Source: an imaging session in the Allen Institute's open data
# One film, two responses: visual cortex in a mouse that runs, pauses and rests

A mouse standing on its wheel ten seconds after a run and the same mouse five minutes later look identical on a speed trace. In this session their visual cortices behaved very differently. During a short pause, the neurons fired as independently as in running, and answered a film in a broadly similar but weaker way. During a long rest, they rose and fell together irregularly, about twice a second, and many answered different moments of the film.

The resting response was a pattern in its own right. It gave way when the mouse became active and came back when the mouse settled again. Resting showings of the film some 20 minutes apart evoked more similar activity, on average, than resting and active showings only a few minutes apart. The shared fluctuation looks like drowsiness in the brain. The changed visual response may begin partly in the eye.

## The circuit and the experiment

Primary visual cortex receives the retinal image through the thalamus, mainly in layer 4, and passes it up to layers 2 and 3. Each neuron responds to particular features in a small part of the visual field, and the cortical surface holds an orderly map of that field. Arousal systems and local inhibitory neurons regulate how strongly the cells respond and how independently they fire.

The animal was a four-month-old male carrying the calcium indicator jGCaMP8s, targeted to cell bodies and expressed across neuron types. Most recorded cells are presumably excitatory, but inhibitory cells are mixed in. Two-photon imaging followed 2,594 neurons, 9.5 times a second, in a column 400 µm wide. They lay in seven planes from 80 to 320 µm deep, covering layers 2 and 3 and probably the top of layer 4. An eighth plane, at 35 µm, held few cells and is left out. Some screen light reached the detector and was removed along with each cell's surrounding background.

The session was passive, with no task or reward. The head-fixed mouse watched films for 76 minutes. Fifty-five clips played once each, and in the middle an 81-second film played 20 times in a row. The films themselves and measurements of the eye were not available.

Three conditions are defined here by the wheel alone. Running, above 5 cm/s, filled 23% of the session. Pauses, meaning stillness 2 to 30 seconds after a run, filled 19%. Rest, meaning stillness more than a minute after a run, filled 34%. Runs lasted about four seconds and alternated with pauses in active spells several minutes long. Eight showings of the repeated film fell in active spells, eight in rest and four across transitions. Resting showings came both first and last, which helps separate state from the passage of time.

## Synchrony builds over minutes and breaks in seconds

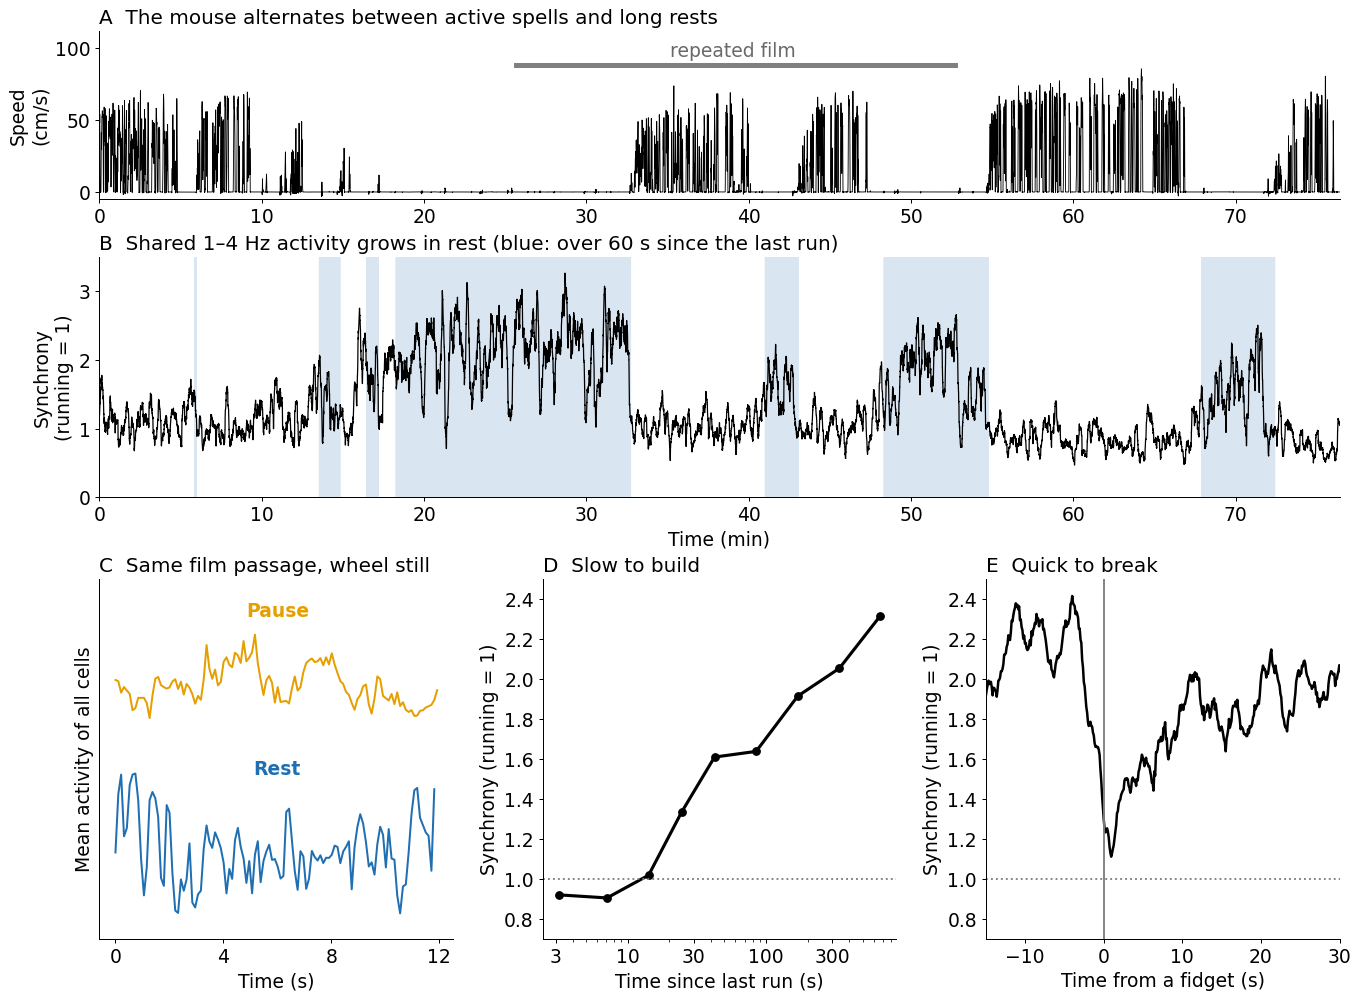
In rest, the whole column fluctuated together. Call synchrony the amplitude of the population's mean activity between 1 and 4 Hz, with its value in running set to 1. It was 1.0 in pauses and 2.0 in rest. The fluctuation was irregular, with no sharp frequency, but its power exceeded that in pauses most near 2 Hz, by a factor of five. Mean activity changed much less. It was 6% lower in rest than in pauses, or up to 25% lower by other measures.

Nearly every cell took part, each weakly. Of all neurons, 88% followed the population significantly, against about two thirds in pauses, and 0.3% opposed it. The average correlation between two cells in this band rose from 0.003 to 0.012. The film did not impose the fluctuation, since only 11% of its variance in rest repeated from one showing to the next. A focus shift is also unlikely, because cell bodies and the out-of-focus tissue around them brightened together.

Stopping did not by itself synchronise the cells. For about 15 seconds after a run they stayed as independent as in running. Synchrony reached 1.6 between 30 and 60 seconds and about 2 after four minutes. It rose in all six breaks from running that lasted over 100 seconds.

The reverse change was fast. The resting mouse fidgeted 29 times, typically nudging the wheel for about a second. Synchrony fell in 27 of these, on average from 2.2 to 1.2. The fall began about two seconds before the wheel moved appreciably, and synchrony had mostly recovered 10 to 15 seconds later.

Other work shows that arousal transmitters such as noradrenaline reduce cortical synchrony (Reitman and colleagues, Nature Neuroscience, 2023). Head-fixed mice also often fall asleep with their eyes open, with raised 1–4 Hz activity (Turner and colleagues, eLife, 2020). The likely mechanism here is a gradual withdrawal of arousal input, which lets cortex and thalamus slip into alternating active and quiet periods, interrupted by brief bursts of arousal. Whether this mouse was drowsy or asleep cannot be decided.

## Many resting cells answer different moments of the film

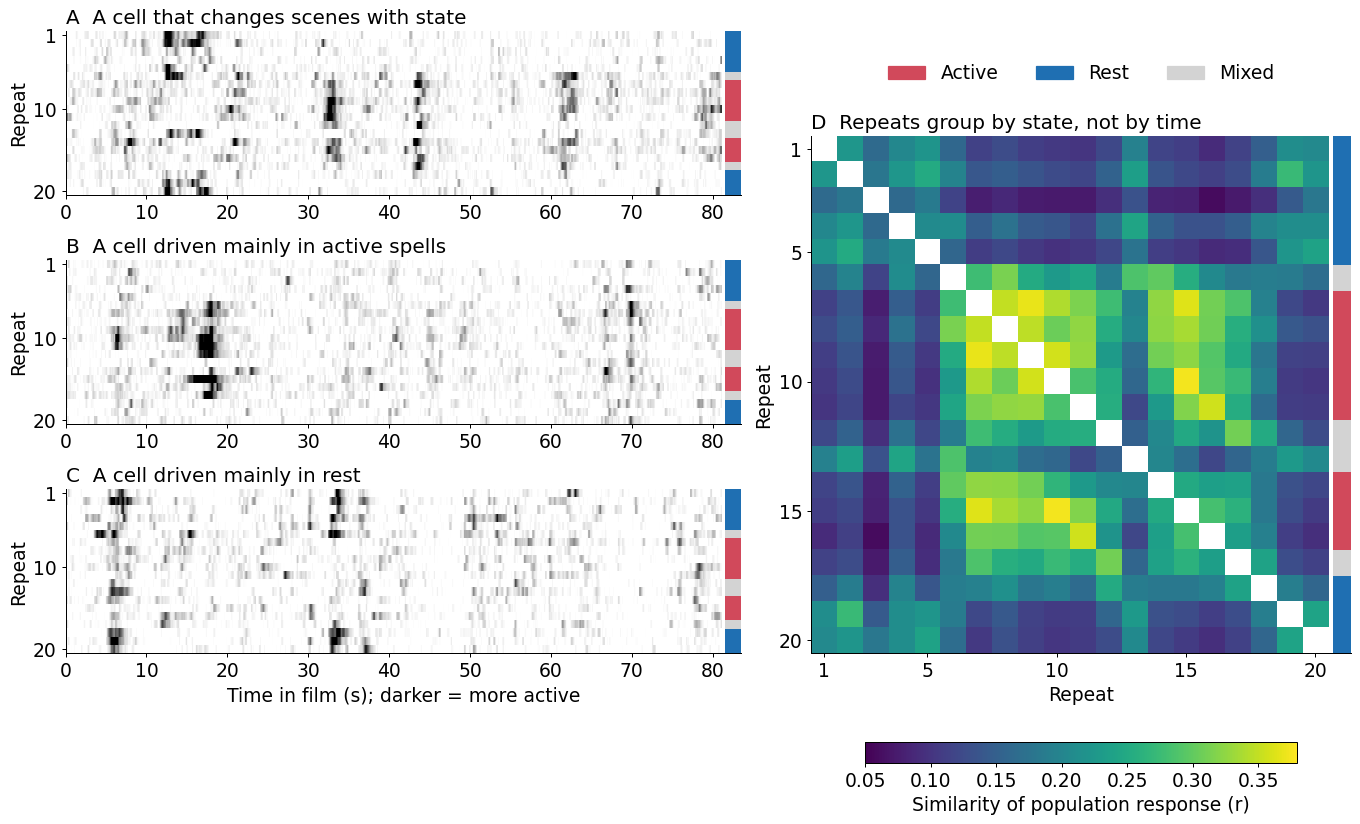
Almost all cells, 96%, responded to the film more repeatably than time-shifted controls. They did so sparsely. In active spells, the 5% of cells most excited at a given moment carried 61% of the repeatable signal. Which cells those were depended on state. The figure shows three examples chosen for clarity. The first answers a passage near 15 seconds in rest, abandons it in active spells for passages near 33, 44 and 62 seconds, and then returns to it.

Across the population, two single active showings correlated at 0.31, two resting showings at 0.20, and one of each at 0.12. Once trial-to-trial noise is allowed for, the active and resting patterns correlated at 0.50. On the same scale, early and late rest correlated at 0.97, and the two active spells at about 1. Among the 1,964 cells clearly driven in both states, 43% had a correlation below 0.5 between their active and resting responses. Fewer than 1% changed that much between two periods in the same state. Cells with a steady baseline brightness changed about as much as the others, which argues against a shift of focus.

Resting responses were smaller overall, 69% of the active amplitude, but weakening does not explain the change. Even with each cell allowed its own gain and threshold, its active response predicted its late resting response at only 0.39. Its early resting response, from fewer and noisier showings, predicted it at 0.52. Some cells also gained. The 131 cells that responded at least 1.5 times more strongly in rest during the early showings were still a median 1.4 times stronger in rest during the late ones.

This would matter to any circuit reading these cells. A readout that learned the active pattern identified the correct half-second of film, out of 162, on 83% of held-out active moments but only 32% of resting ones. A readout that learned the resting pattern scored 69% in rest and 45% in active spells. Chance was 0.6%, so much was shared. The resting cortex still carried a detailed account of the film, with the cells partly reassigned.

## The visual pattern changes more slowly than synchrony

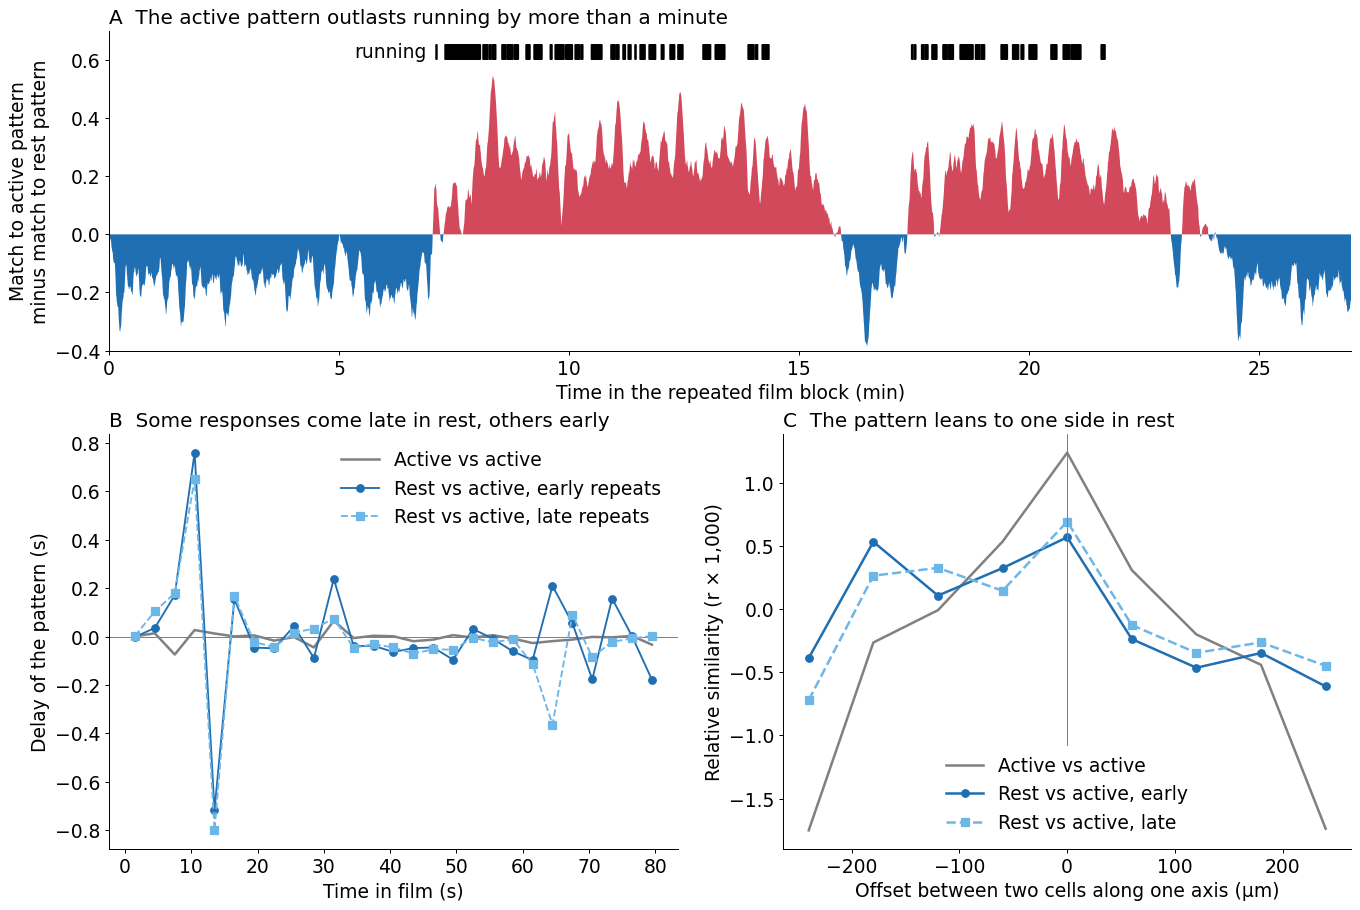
The active pattern did not need movement. On a scale where positive values favour the active pattern and negative values the resting one, the population scored 0.26 in running, 0.22 in pauses and −0.13 in rest. After each of the two active spells the active pattern waned gradually, first crossing over about 85 seconds beyond the last run (panel A). The cells regained it around the time running resumed.

An obvious guess is that synchrony itself rewrites the response. The fidgets argue against that. Twelve occurred during the repeated film. Over the following five seconds synchrony dropped from 2.3 to 1.4, yet the pattern score barely moved, from −0.13 to −0.10. Even in moments of long rest when synchrony was as low as in running, the cells favoured the resting pattern 71% of the time, against about 90% at other resting moments.

The separation was incomplete. The readout trained on active showings did better in the least synchronous resting moments than in the most synchronous, 46% against 23%. And one bout of fidgeting, just after the second crossing, brought the active pattern back for about 25 seconds. Still, two processes seem to be at work, though both may follow the same arousal signal. One sets synchrony and yields to nearly every brief arousal. A slower one sets which cells answer which scene, and usually needs more than a fidget to reset it.

## Part of the change may be a displaced image

One candidate for the slower process is the resting position of the eye. If the eye settles at a slightly different angle, every neuron views a different part of the screen, and its response changes with no change in the cortex. That idea makes two predictions, and each found modest support.

First, moving objects should reach a displaced receptive field early or late, depending on their direction. Over the whole film the resting response had no net delay. But in 8 of 27 three-second passages it led or lagged the active response by more than 0.1 seconds (panel B). One passage came about 0.7 seconds late and the next about as early. Within a state, at most one passage shifted by more than 0.1 seconds. Independent early and late sets of showings agreed in part, with a rank correlation of 0.59, or less by most other measures. Only about four passages, mostly in the film's first 18 seconds, shifted that far the same way in both sets. Undoing the delays restored almost none of the lost similarity between the states.

Second, a displaced image should slide activity across the cortical map. A cell's active response did resemble the resting responses of neighbours on one side more than those on the other (panel C). The effect was tiny, and its strength depended on the measure. It leaned the same way in both sets of showings and in about 20 of the 27 passages, whereas comparisons within a state leaned either way about equally often. The size of the slide is poorly determined, from about 10 to 70 µm.

A shift of gaze is thus a plausible cause of part of the change, but it is an inference from neurons alone, and how much it explains is unknown. A narrower pupil, a drooping eyelid or altered thalamic transmission could all contribute. These data do not show that cortical neurons changed the features they prefer.

## Running adds gain, least in the deepest cells

Comparing running with pauses largely separates movement from the slow descent into rest. At matched moments of the film, the repeatable visual response was 1.42 times larger in running than in pauses, while in rest it was 0.78 times its size in pauses. Mean activity also rose with running, by 17% to about 40% depending on the measure. Over the session, 34% of cells were significantly more active in running than in pauses and 11% were less active.

The gain was 1.58 at 80 µm, about 1.4 to 1.5 through the middle planes, and 1.21 at 320 µm. The low value in the deepest plane is the firmest part of this gradient, and it held among equally bright cells. Running was not a pure amplifier either. The running and pausing patterns correlated at 0.66 after allowing for noise, against 0.51 for pausing and resting. The division into two patterns is therefore a simplification, with further variation inside the active one.

Running is known to alter film responses already in the thalamus, and to make eye position more variable (Spacek and colleagues, eLife, 2022). In cortex it recruits several classes of inhibitory neuron, in a way that simple release from inhibition does not explain (Pakan and colleagues, eLife, 2016). The gradient seen here would fit a modest gain arriving from below and further amplification in the upper layers. With one plane per depth, that remains a suggestion.

## A few hundred mixed cells carry the film

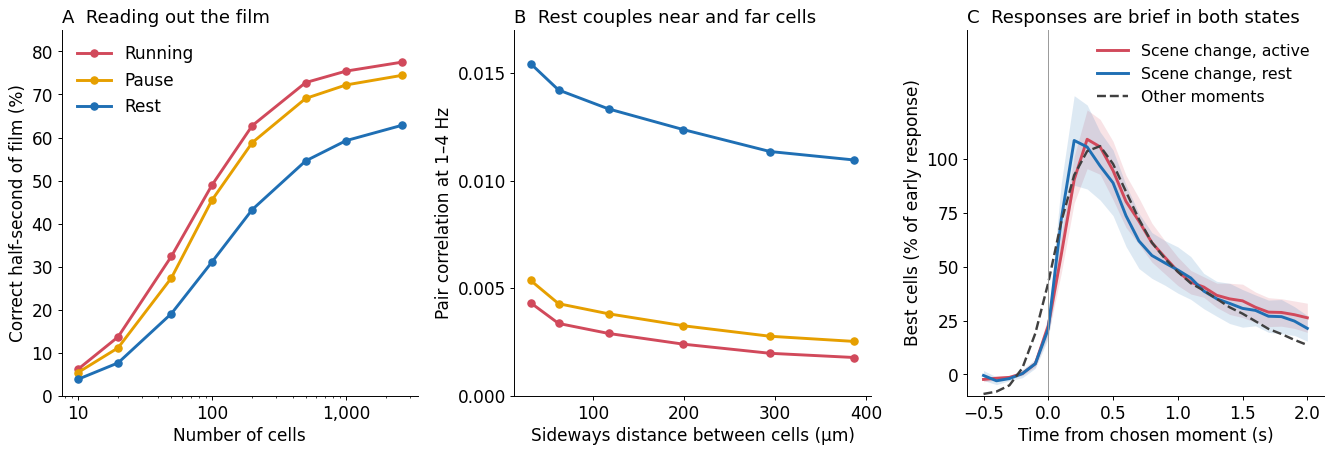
The film accounted for only 12% of a typical cell's frame-to-frame variance, but small groups were informative. With one simple readout trained across all states, 100 random cells identified the correct half-second about 50% of the time in running, 44% in pauses and 32% in rest. Five hundred cells reached 73%, 69% and 54%, and the full population 77%, 75% and 63% (panel A). The large gain of running thus bought little accuracy once many cells were pooled. Rest cost more, and 200 resting cells did about as well as 100 pausing ones.

The same cells reported behaviour. From one second of activity, 100 cells distinguished running from pausing with 93% accuracy and pausing from rest with 78%, where chance is 50%. All cells together reached 99% and 88%.

Small groups probably work because the cells are so unlike each other. Pooled over depths, the film responses of two cells correlated at 0.028 on average when 20 to 40 µm apart sideways and 0.025 when more than 350 µm apart. Cells stacked directly above one another were hardly more alike, at 0.031, and close neighbours in the same plane only about a third more alike than distant ones. This fits the known fine-scale mixing of feature preferences in mouse visual cortex. Responses were most repeatable at 240 µm and least at 80 µm, though the former cells were also the brightest and the latter the dimmest.

The resting fluctuation ignored this diversity. It added nearly the same correlation to near and far pairs, which went from 0.005 to 0.015 and from 0.002 to 0.011 respectively (panel B). It coupled cells about twice as strongly at 280 to 320 µm as at 80 µm, a difference that signal quality may exaggerate. Its source is probably a network much wider than the imaged column.

## Responses are brief but keep their pattern across repeats

Steps in the stray screen light marked 17 probable scene changes. The most responsive cells, chosen on separate showings, peaked within about a third of a second. A little over 1.5 seconds after the change they retained 31% of their early response in active spells and 29% in rest (panel C). The fraction varied widely between scenes, with no consistent difference between the states. Cells picked the same way at other moments of the film faded at least as much, to about 23%. Depressing synapses and slow potassium currents may contribute, but a moving picture that drives each cell only briefly, followed by the indicator's own decay, could produce the same curves.

Over the whole film, rest preserved about 90% of the amplitude of repeatable response components faster than 2 Hz, but only 65 to 73% of those slower than 1 Hz. The fast components were just 2% of the signal, however, and the contrast largely vanished when firing was estimated from the fluorescence. It is weak evidence that resting cells sustain their responses less well.

Over tens of minutes the pattern was stable. Within a state, showings far apart were as similar as adjacent ones. Activity during running did fall by 20% from the start of the session to the end. But baseline fluorescence fell by 23% and the focus drifted 5 to 7 µm, so that decline is no evidence of habituation.

## What this session adds

Responses to natural films are known to drift over weeks (Marks and Goard, Nature Communications, 2021). In this one mouse, a large and reversible change took about a minute and a half of standing still, and the first seven showings alone could have been mistaken for rapid learning. The evidence for the changed pattern rests on only two active spells and the rests around them. It nevertheless shows that stillness is more than one condition for visual cortex. How long the animal had been still predicted both how independently its neurons fired and which of them answered a given scene.

